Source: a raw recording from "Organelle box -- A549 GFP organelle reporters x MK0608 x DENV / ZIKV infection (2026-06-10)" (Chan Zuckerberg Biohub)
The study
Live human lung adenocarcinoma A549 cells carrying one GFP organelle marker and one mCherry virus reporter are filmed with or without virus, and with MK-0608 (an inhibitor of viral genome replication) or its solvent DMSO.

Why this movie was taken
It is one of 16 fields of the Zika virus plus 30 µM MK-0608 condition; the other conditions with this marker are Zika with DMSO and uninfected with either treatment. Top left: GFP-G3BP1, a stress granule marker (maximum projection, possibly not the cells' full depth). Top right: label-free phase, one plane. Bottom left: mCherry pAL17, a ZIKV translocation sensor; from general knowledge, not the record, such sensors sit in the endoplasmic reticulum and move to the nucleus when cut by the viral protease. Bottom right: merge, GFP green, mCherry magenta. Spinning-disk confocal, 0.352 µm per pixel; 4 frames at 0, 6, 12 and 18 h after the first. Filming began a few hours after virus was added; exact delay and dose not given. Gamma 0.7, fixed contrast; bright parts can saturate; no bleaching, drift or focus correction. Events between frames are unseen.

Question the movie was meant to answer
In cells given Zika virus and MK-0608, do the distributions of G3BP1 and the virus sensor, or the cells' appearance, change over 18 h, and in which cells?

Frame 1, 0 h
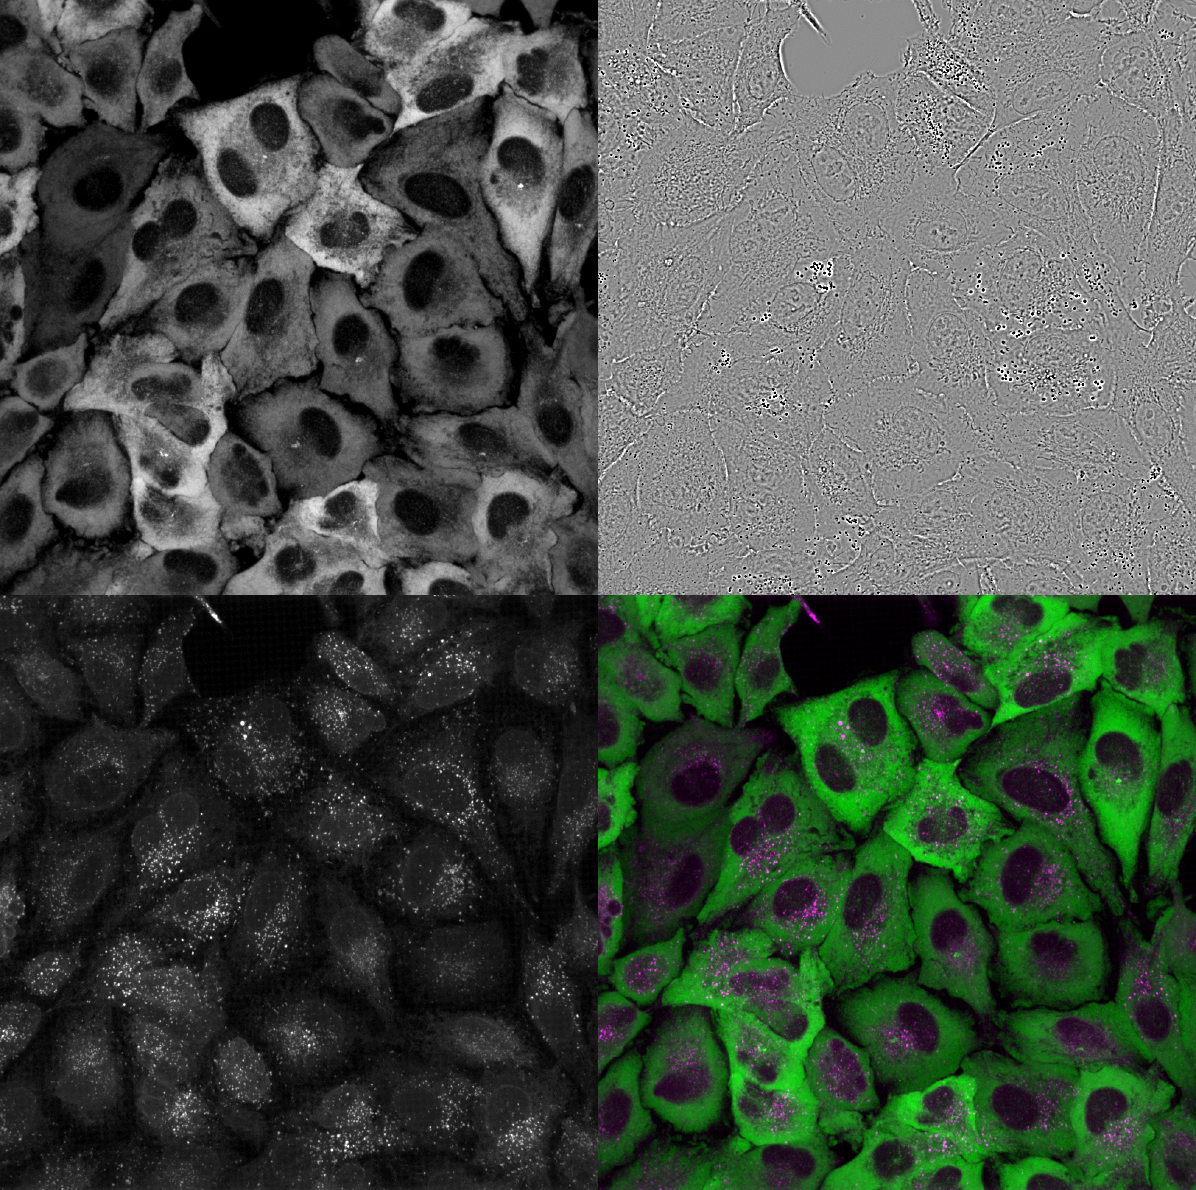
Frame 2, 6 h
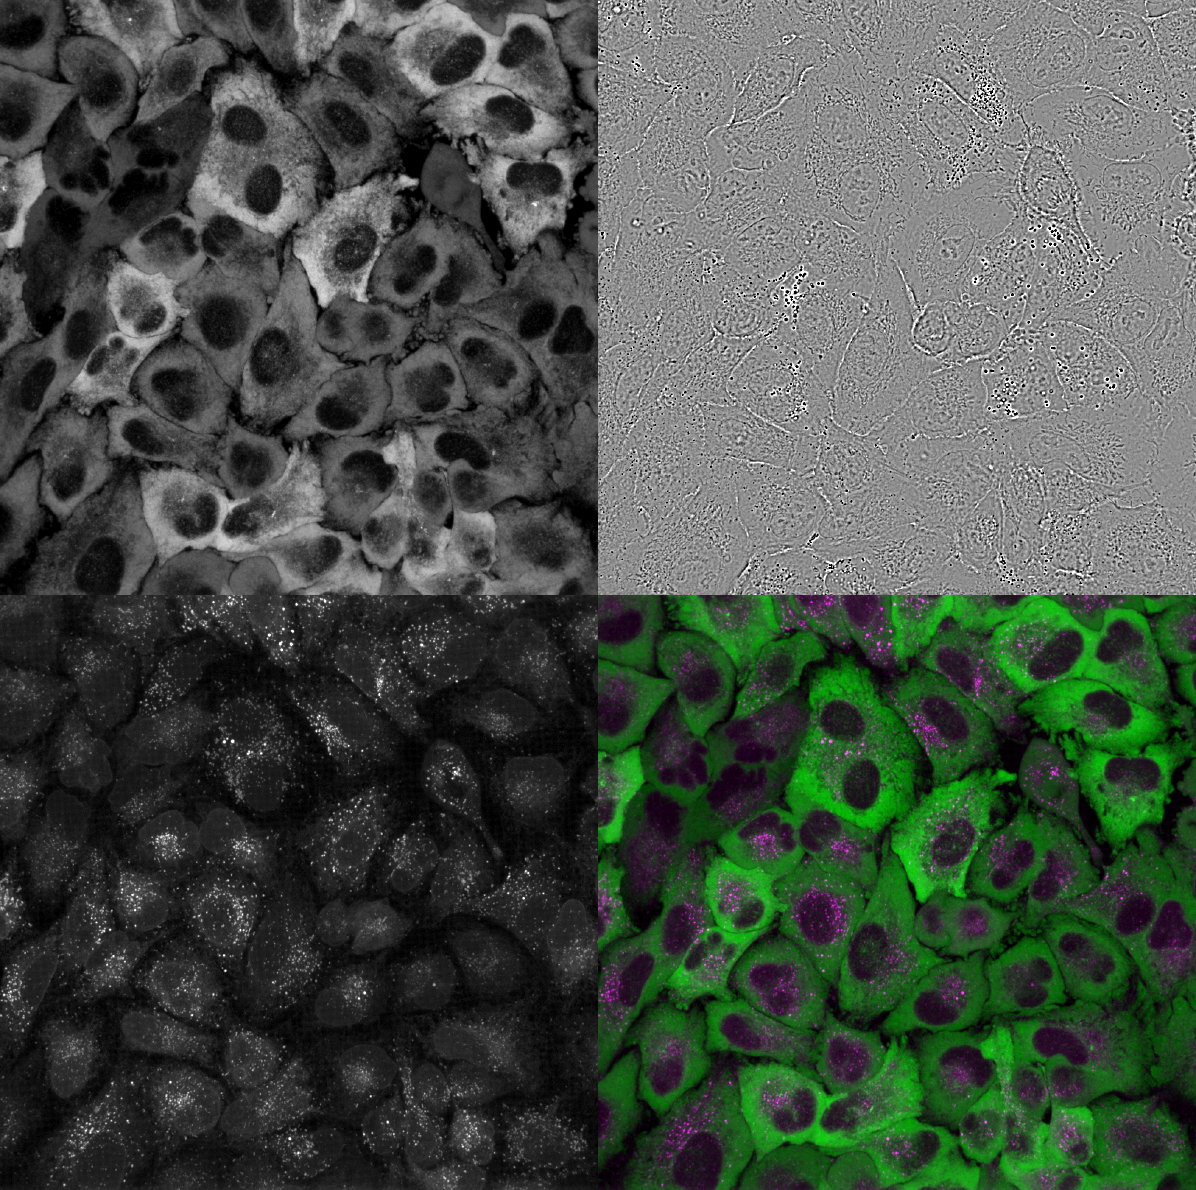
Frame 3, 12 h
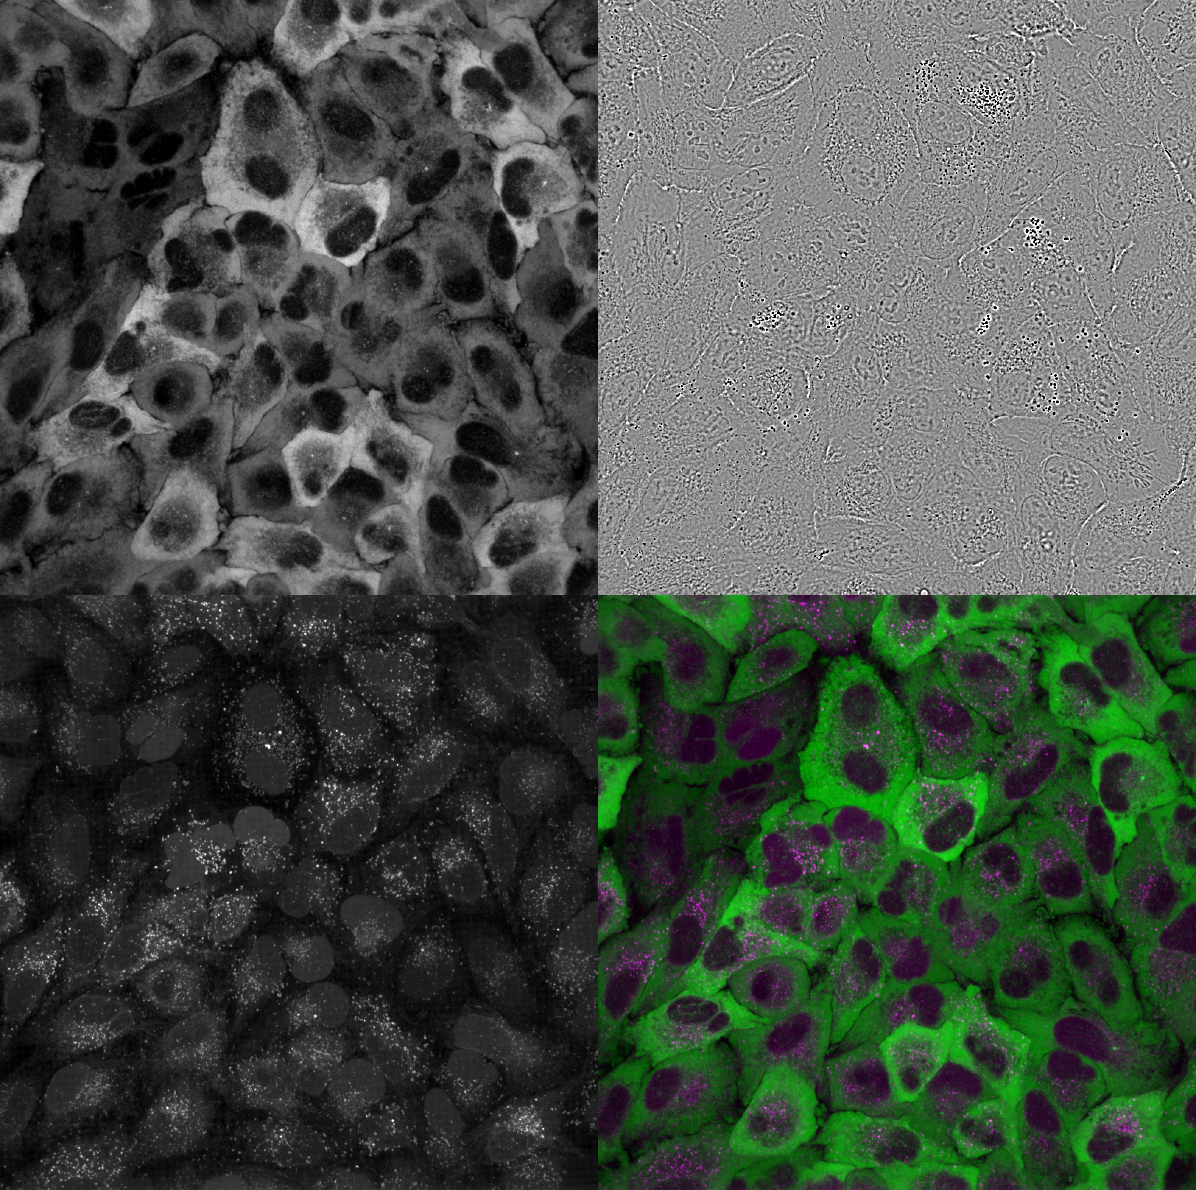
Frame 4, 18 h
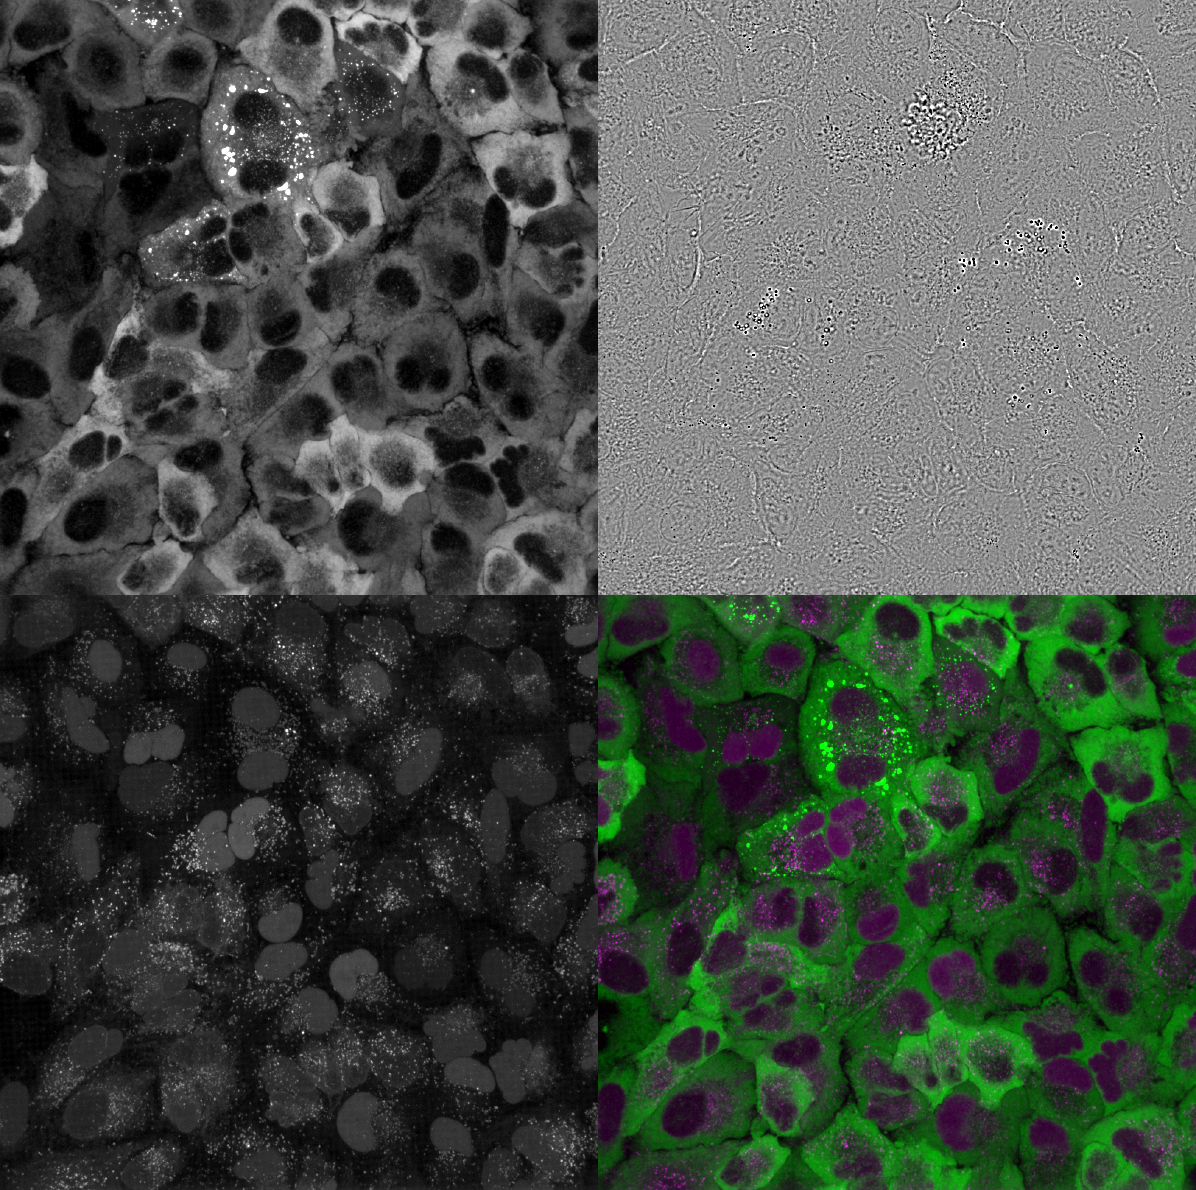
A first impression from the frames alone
The virus sensor enters nuclei in a growing minority of cells despite 30 µM MK-0608. No nucleus is clearly filled with mCherry at 0 or 6 h. About a fifth of measurable nuclei are filled at 12 h and about 40% at 18 h, while uninfected comparison fields stay near baseline. Nuclear entry is the change expected from NS2B-NS3 cleavage, which needs viral protein. A blocker of RNA synthesis should leave only protein made from incoming genomes. The continued rise after 12 h could mean incomplete inhibition, slow accumulation of cleaved mCherry from a small early protease pool, or spread to new cells. The last two would look alike at 6 h sampling.

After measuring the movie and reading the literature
Zika sensor enters nuclei late despite MK-0608
In one of two Zika-infected fields given the replication blocker MK-0608, a sensor built to report the viral protease was in 34 of 60 measured nuclei by 18 hours, against 7 of 145 in uninfected drug-treated fields, but the second infected field (5 of 52) stayed at background, and why is untested.

The Zika sensor enters nuclei late in this drug-treated field, but not above background in the other one opened. At 0 and 6 h mCherry is reticular and punctate, with nuclei near cytoplasmic level. By a rule that scores 2-14% in uninfected fields, 12/63 nuclei (19%) are filled at 12 h and 34/60 (57%) at 18 h; a stricter cut gives 43%. The cytoplasmic ring dims as nuclei brighten and the panel mean stays nearly flat, as expected of redistribution. The binucleate cell goes from 0.9/1.5 to 2.3/3.3 to 9.1/5.7 across 6, 12 and 18 h, partly because its ring darkens; the two notched cells may have begun by 6 h. The 12 h excess is modest (p=0.03), the 18 h excess very large.

Comparison fields limit the claim. Three of three uninfected fields, two with drug, stay flat, so drug alone, crowding, bleaching and image projection do not explain the rise. The one DMSO-infected field goes 5, 34, 80, 65%. D6_15 resembles that curve about 8 h later and dimmer, but this compares single fields from two wells, and unequal infection would look the same. The second drug-treated field of the well, D6_0, is at background (5/52 at 18 h, p=0.31), with a few filled nuclei by eye. So this describes one field, not the treatment.

The cause is untested: no viral RNA, NS3, protease inhibitor or non-cleavable sensor. I favour incomplete, delayed inhibition. Published Vero data put 30 µM between 22 µM (1.7 log10) and 45 µM (3.9 log10), though 11 µM nearly abolished antigen there. The steepest rise is at 12-18 h, and 4 of 5 cells with G3BP1 granules by eye have filled nuclei; yet most filled cells have no granules, and my automated spot count did not separate granules from background. Protease made only from incoming genomes remains open. Spread is unsupported rather than excluded: clustering p=0.16 and 0.22, distance p=0.34, few cells. Three of 13 linked cells lost their filled status from 12 to 18 h, so tracking is noisy.

No paper accompanies the record. The nearest work I opened shows protease-driven nuclear entry of such a reporter in ZIKV-infected A549 cells from 8-9.5 h; partial action of this nucleoside is known in Vero. Only their combination in living single cells was not found, in few searches. This is an ordinary sign of imperfect inhibition. The 34/60 against 5/52 contrast within one well deserves a count across all 16 fields.

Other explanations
A. Protease from incoming genomes only, with slow accumulation of cleaved mCherry (about 20%). For: the drug should not block first-round translation; entry is slow and dim. Against: the rise is steepest at 12-18 h, and granules appear at 18 h, though in few cells. Not excluded; needs viral RNA and NS3 staining.
B. Uneven infection or drug exposure, or spread from a few cells, as the main cause (about 15%; may coexist). For: 34/60 in D6_15 against 5/52 in D6_0, one well (p~1e-7). Against spread: filled cells not significantly clustered (join-count p=0.16 at 12 h, 0.22 at 18 h); newly filled cells not significantly nearer to 12 h-filled ones (medians 64 against 75 px, n=14 and 20, p=0.34). Trends point weakly toward clustering, and the test has little power, so spread is unsupported rather than excluded.
C. Drug toxicity, crowding or passive mCherry leakage (about 3%). Against: flat in 2 of 2 uninfected MK fields.
D. Focus, projection, display or segmentation artefact (about 2%). Against; visible by eye in a check.

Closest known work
Nearest, PMC5850402 (passages read): A549 cells, ZIKV-cleaved NLS reporter; nuclear entry first seen at 8-9.5 h, NS3 and cleavage at about 8 h, fraction of cells rises within 28 h, none in mock. Differs: GFP NS4B-NS5 reporter; no MK-0608 in the passages read.
PMC9640912 (passages read): ER-anchored DENV reporter, entry from about 8 h, half-maximal at about 14 h; catalytically dead protease gives none. Differs: DENV; no MK-0608 in the passages read.
PMC4862633 (passages read): 7DMA, the same compound as MK-0608 (established knowledge), against ZIKV in Vero; partial inhibition around 22 µM, addition delayable to about 10 h. Differs: population assays, no live single cells.
Not opened (abstracts only): PMC10653888, PKR-dependent eIF2alpha phosphorylation peaking at 24 h; PMC5697845, DENV NS3 translocation sensor.
Left as new: only the combination, a live single-cell sensor under MK-0608, in one field.

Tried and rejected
First segmentation used a red panel crop 3 px off and gave NaNs where the ring was zero; corrected in a check. Clustering and neighbour-distance tests for spread were null. GFP spot counts did not isolate stress granules (about 370-1800 in every field) and, as a measurement, do not support a granule rise specific to infection in D6_15 (1031 at 0 h, 1016 at 18 h, though up from 615 at 12 h); granules are reported by eye only. Linking 12 to 18 h matched 47 cells: 14 of 34 unfilled became filled, but 3 of 13 filled became unfilled, which is mismatch, threshold noise or real loss. The DMSO field also fell, 80 to 65%. Uninfected+MK field 002001 scored 14% at 0 h (7/50), D6_0 11% at 6 h (5/45): single-frame values up to 14% are background.

